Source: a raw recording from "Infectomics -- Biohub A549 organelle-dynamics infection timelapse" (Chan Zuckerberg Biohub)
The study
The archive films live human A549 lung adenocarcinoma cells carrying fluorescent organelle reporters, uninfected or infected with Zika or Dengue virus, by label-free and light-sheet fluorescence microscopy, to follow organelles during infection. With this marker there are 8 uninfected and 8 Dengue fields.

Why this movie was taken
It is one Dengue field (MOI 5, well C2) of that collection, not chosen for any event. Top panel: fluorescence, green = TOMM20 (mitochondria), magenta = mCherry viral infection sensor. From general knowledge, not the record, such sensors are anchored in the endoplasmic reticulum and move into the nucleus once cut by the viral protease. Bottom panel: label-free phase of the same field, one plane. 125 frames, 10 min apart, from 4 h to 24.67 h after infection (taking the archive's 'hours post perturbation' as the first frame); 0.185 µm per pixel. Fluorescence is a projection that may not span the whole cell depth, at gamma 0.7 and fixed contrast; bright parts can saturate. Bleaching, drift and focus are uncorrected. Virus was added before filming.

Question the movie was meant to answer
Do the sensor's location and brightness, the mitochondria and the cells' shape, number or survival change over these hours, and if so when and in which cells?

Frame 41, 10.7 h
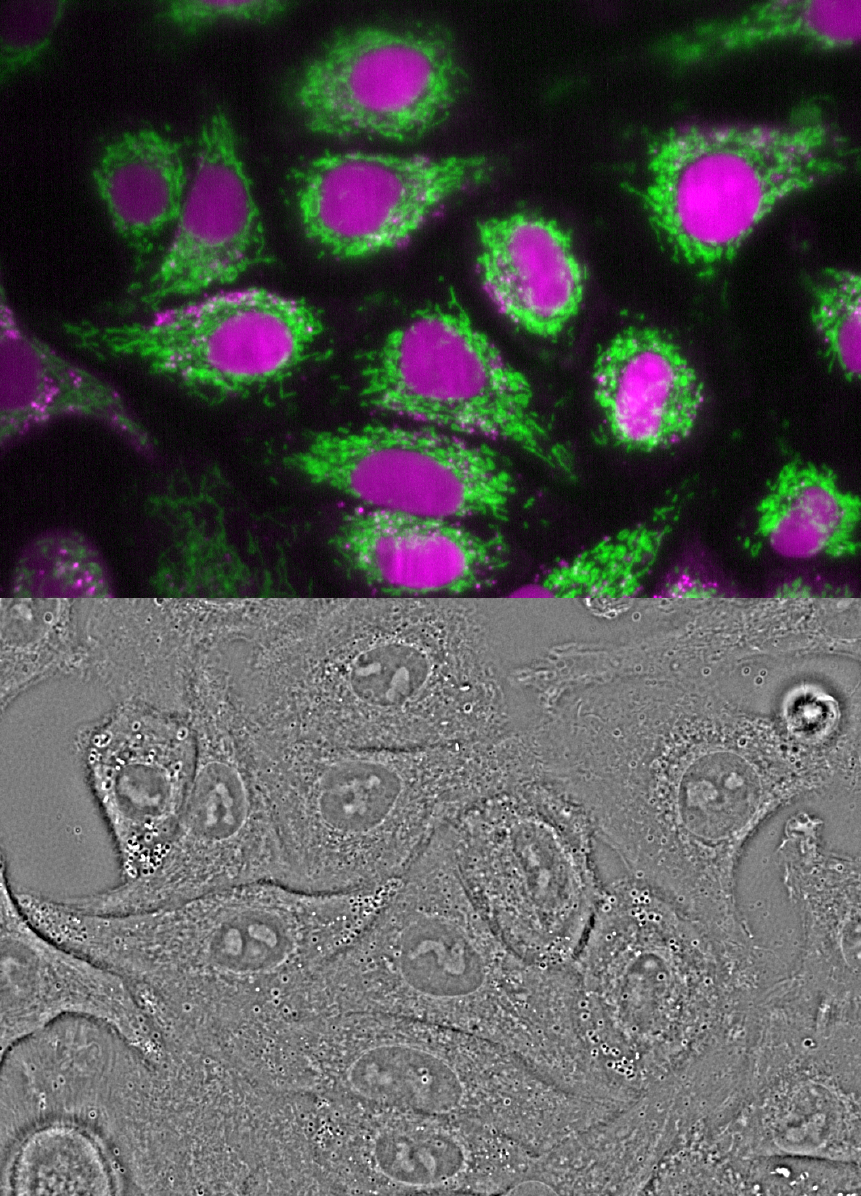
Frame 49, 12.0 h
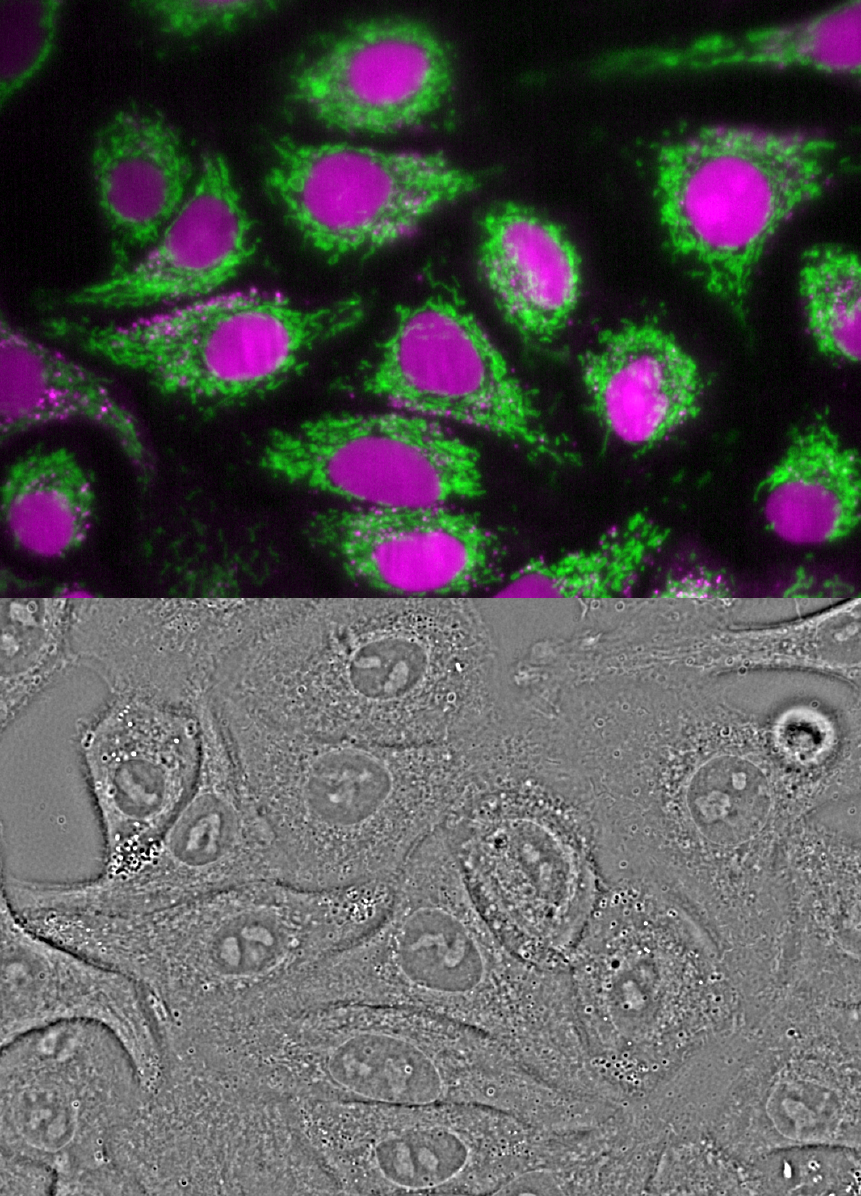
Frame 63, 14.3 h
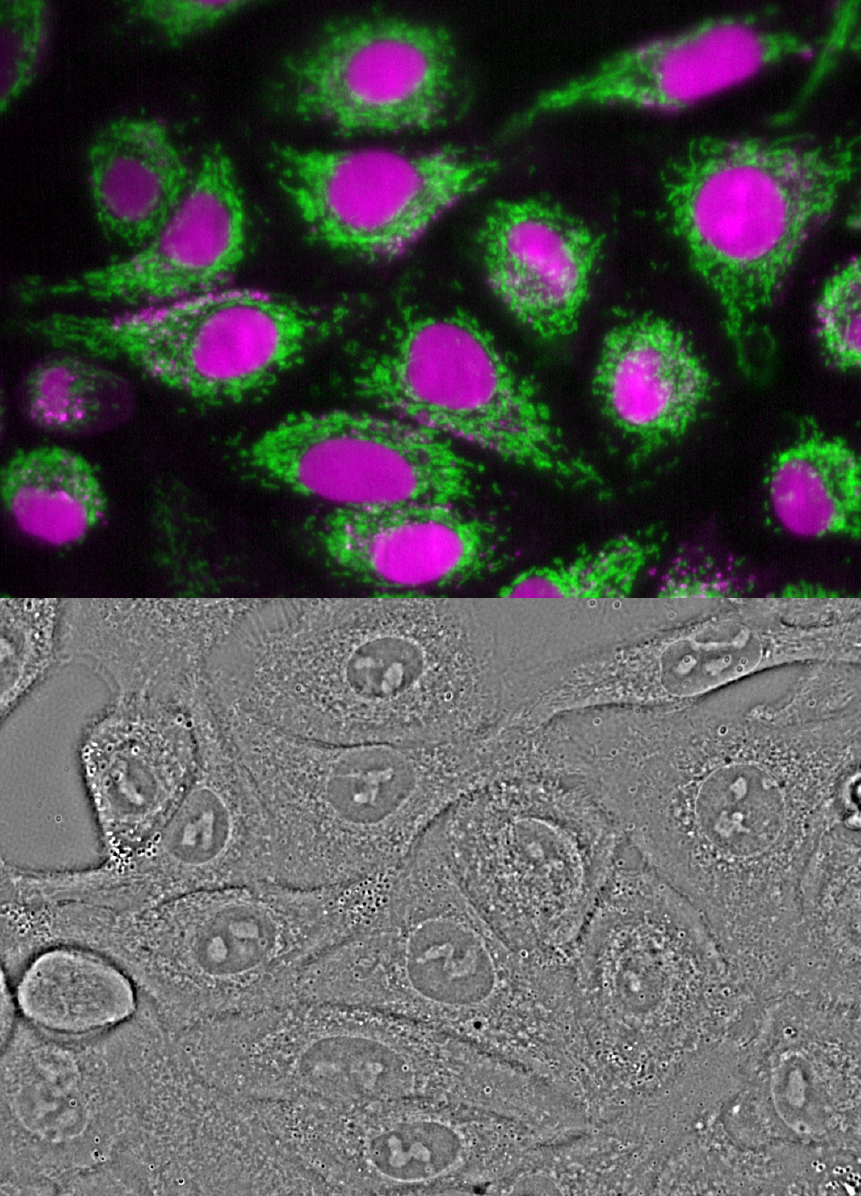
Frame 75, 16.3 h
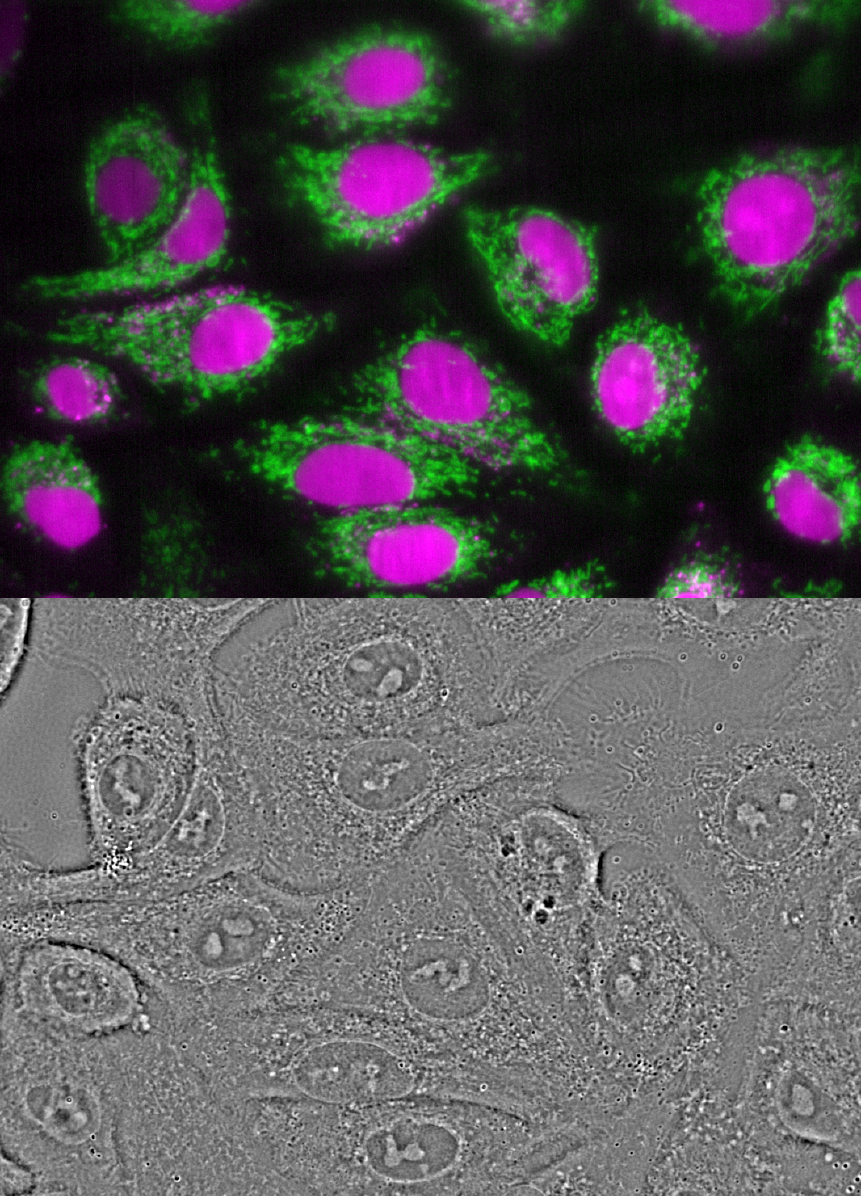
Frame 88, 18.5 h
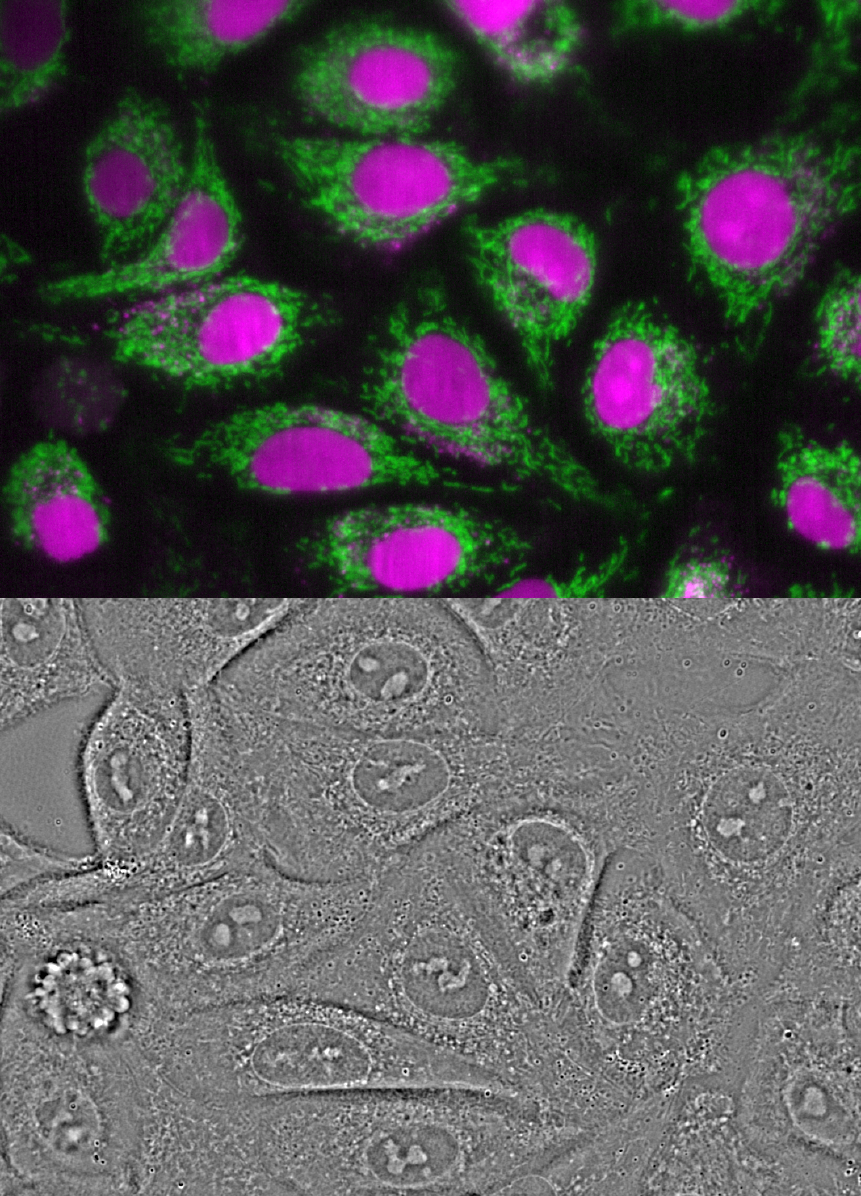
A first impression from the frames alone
Organelles first pile over the nucleus, then move to one side of an indented nucleus. Frames: both adjacent cells begin with a tight mitochondrial ring. Mitochondria and sensor puncta overlap the nucleus from about 10-12 h, then clear to one side by about 15-16.5 h. Afterwards the nuclear face toward that side is flat or notched, clearly so in the oval cell from 19.3 h to the end and in the vacuolated cell from 17.5 h. The lower-right daughter also keeps a one-sided mitochondrial cap. Known: flaviviruses build perinuclear ER replication compartments, and Zika has been reported to reshape cytoskeleton and nuclei around them. Inference: the notch may mark a growing viral membrane compartment or a repositioned centrosome and Golgi. The notes describe the movements separately but not this shared sequence.

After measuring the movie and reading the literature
Mitochondria shift beside one lastingly dented nucleus
In 2 of 19 tracked cells from dengue-infected cultures, mitochondria first lay over the nucleus and then gathered on one side, and in one of them the nucleus kept a dent there; uninfected cells make the same mitochondrial move, and whether lasting dents are commoner with dengue is not settled.

The organelle movement described is real in two touching dengue-field cells, but its link to infection is not established. Neither the stains that would show what fills the nuclear dent nor a fully blind comparison across several wells could be run, and the automatic comparison of notch depth found no difference from uninfected cells (p 0.46-0.61).

In the two cells, a ring of mitochondria first surrounds an oval nucleus. As the infection sensor fills the nucleus, mitochondria spread over it, most strongly at about 14-16 h, then withdraw at about 16-18 h. Signal over the nuclear core, relative to its surroundings, peaks at 0.19 and 0.24 and falls to about 0.01. The vacuolated cell then holds a notch 1.3-1.5 um deep pointing at the mitochondrial cap. The oval cell is only flattened (0.6-0.7 um), and its earlier, deeper notch may be mitochondria hiding the nuclear edge in the projection. The lower-right daughter does not belong: it is one-sided from the start and its nucleus stays convex. Of 19 tracked nuclei, 2 show the movement and 1 shows the movement followed by a clear notch.

The movement is not a mark of infection. An uninfected cell carries mitochondria over its nucleus and then to one side within two hours, before dividing. Another forms a cap around a bright sensor patch while its nucleus flattens for about two hours.

Lasting dents may be commoner with dengue, but the evidence is borderline. In shuffled green-only crops at the last frame I scored concave nuclei in 5 of 16 dengue and 0 of 12 uninfected cells (p 0.053), and flat or concave in 10 against 2 (p 0.023); at frame 90 neither differed. I had seen some cells beforehand, one concave case was dying, another measured nearly convex, and the comparison is one well against one. The most bean-shaped dengue nucleus was bilobed from about 9 h.

Published work makes a viral compartment reasonable. Zika bends nuclei into a bean shape beside its ER-derived compartment and dengue-2 builds similar compartments, though more slowly (PMC8699624). In A549 cells, West Nile and Zika replication sites gather on one side, and in West Nile infection mitochondria condense with them (PMC13288479). I put the viral compartment, or the host response to it, at about 0.45 for the single clear notch, with an ordinary centrosome, Golgi or vimentin effect the main rival. That cause is inferred. What is left as new is one live time sequence in one cell, a modest case of a known kind.

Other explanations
Ordinary centrosome/Golgi zone or vimentin without a viral compartment: about 0.3 for the notch. For: sensor-bright juxtanuclear patch with transient nuclear flattening in an uninfected cell; vimentin gathers at nuclear concavities in uninfected breast cancer cells (PMC11647624, abstract only). Against: that uninfected flattening lasted about 2 h, not 8 h.
Pre-existing nuclear shape: the most kidney-shaped nucleus (field C_2_000000) is already bilobed at frame 30 and stays so (1.5-2.8 um). Likely there; unlikely in the vacuolated cell, whose nucleus began oval.
Projection masking or nuclear tilt: explains the early apparent notches; masking is excluded for the late one by low overlap, tilt is not excluded.
Crowding between the two touching cells: about 0.15 as a contributor. For: they change together beside a strong phase edge from about frame 78. Against: the notch faces the organelle cap, not the shared border.
Pre-death contraction: only the oval cell's last frames.

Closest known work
Nearest: PMC8699624 (opened passages). Zika in SNB19 cells: ER compact around the nucleus at 12 h, one large compartment beside it by 24 h, nucleus 'typically distorted into a concave bean-like shape' next to it; dengue-2 forms similar compartments, mature at 48 h. Same: concavity facing a one-sided compartment. Differs: cell line, virus for the nuclear-shape statement, mostly fixed cells, no mitochondrial time course. Left as new: one dengue A549 cell followed live, with the time order of mitochondrial overlap, clearing and lasting notch.
PMC13288479 (opened passages). West Nile and Zika in A549: replication vesicles around the nucleus at 16 h, one-sided at the centrosome by 30 h with a vimentin cage; mitochondria condense with them (shown for West Nile). Same: cell line, one-sidedness. Differs: virus, fixed cells, no nuclear-shape statement in the passages read.
PMC10754076 (opened passages). Live Zika ER clusters merge into a perinuclear compartment; dengue also forms one. Differs: ER, no nuclear dent in the passages read.
PMC9640912 (opened passages). Live dengue ER/protease reporter, perinuclear ER increases. Differs: no nuclear shape in the passages read.
PMC13517270 (opened passages). Zika NS3 alone builds a juxtanuclear compartment with centrosome and Golgi; no match for nuclear indentation terms.

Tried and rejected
MEASUREMENTS AGAINST THE READING. Automatic contours: no difference in notch depth; they smooth shallow notches and under-size some uninfected nuclei, so this is a weak negative. At the 0.9 um cut-off, uninfected vs dengue: 0/10 vs 4/30, 0/14 vs 2/35, 1/14 vs 4/30 at frames 60, 90, 125. The pooled visual result (concave 7/32 vs 0/24, p 0.016; flat or concave 17/32 vs 3/24, p 0.002) counted some cells twice and is replaced by the per-frame counts. The scoring was only partly blind, as I had seen some cells. Of the five dengue crops scored concave at frame 125, one is the dying oval cell and one (o5b3) measured only 0.4-0.6 um in tracking. Among 19 tracked nuclei, only 3 had depths of at least 1 um in frames 87-118 (vacuolated cell; the already bilobed nucleus; o5b2), the last two with overlap 0.06-0.14 that could mask the edge.
FAILED ANALYSES. First tracker gave no output; the next ran out of memory part-way and was rewritten. Segmentation before sensor arrival or at the frame edge was discarded, including early values for the daughter, o5right and o5top. Sensor thresholding cannot be applied to uninfected nuclei.
REJECTED. One-sided caps as a dengue sign: common uninfected. B2 shows caps from frame 1 with no nuclear marker, so it was not scored.

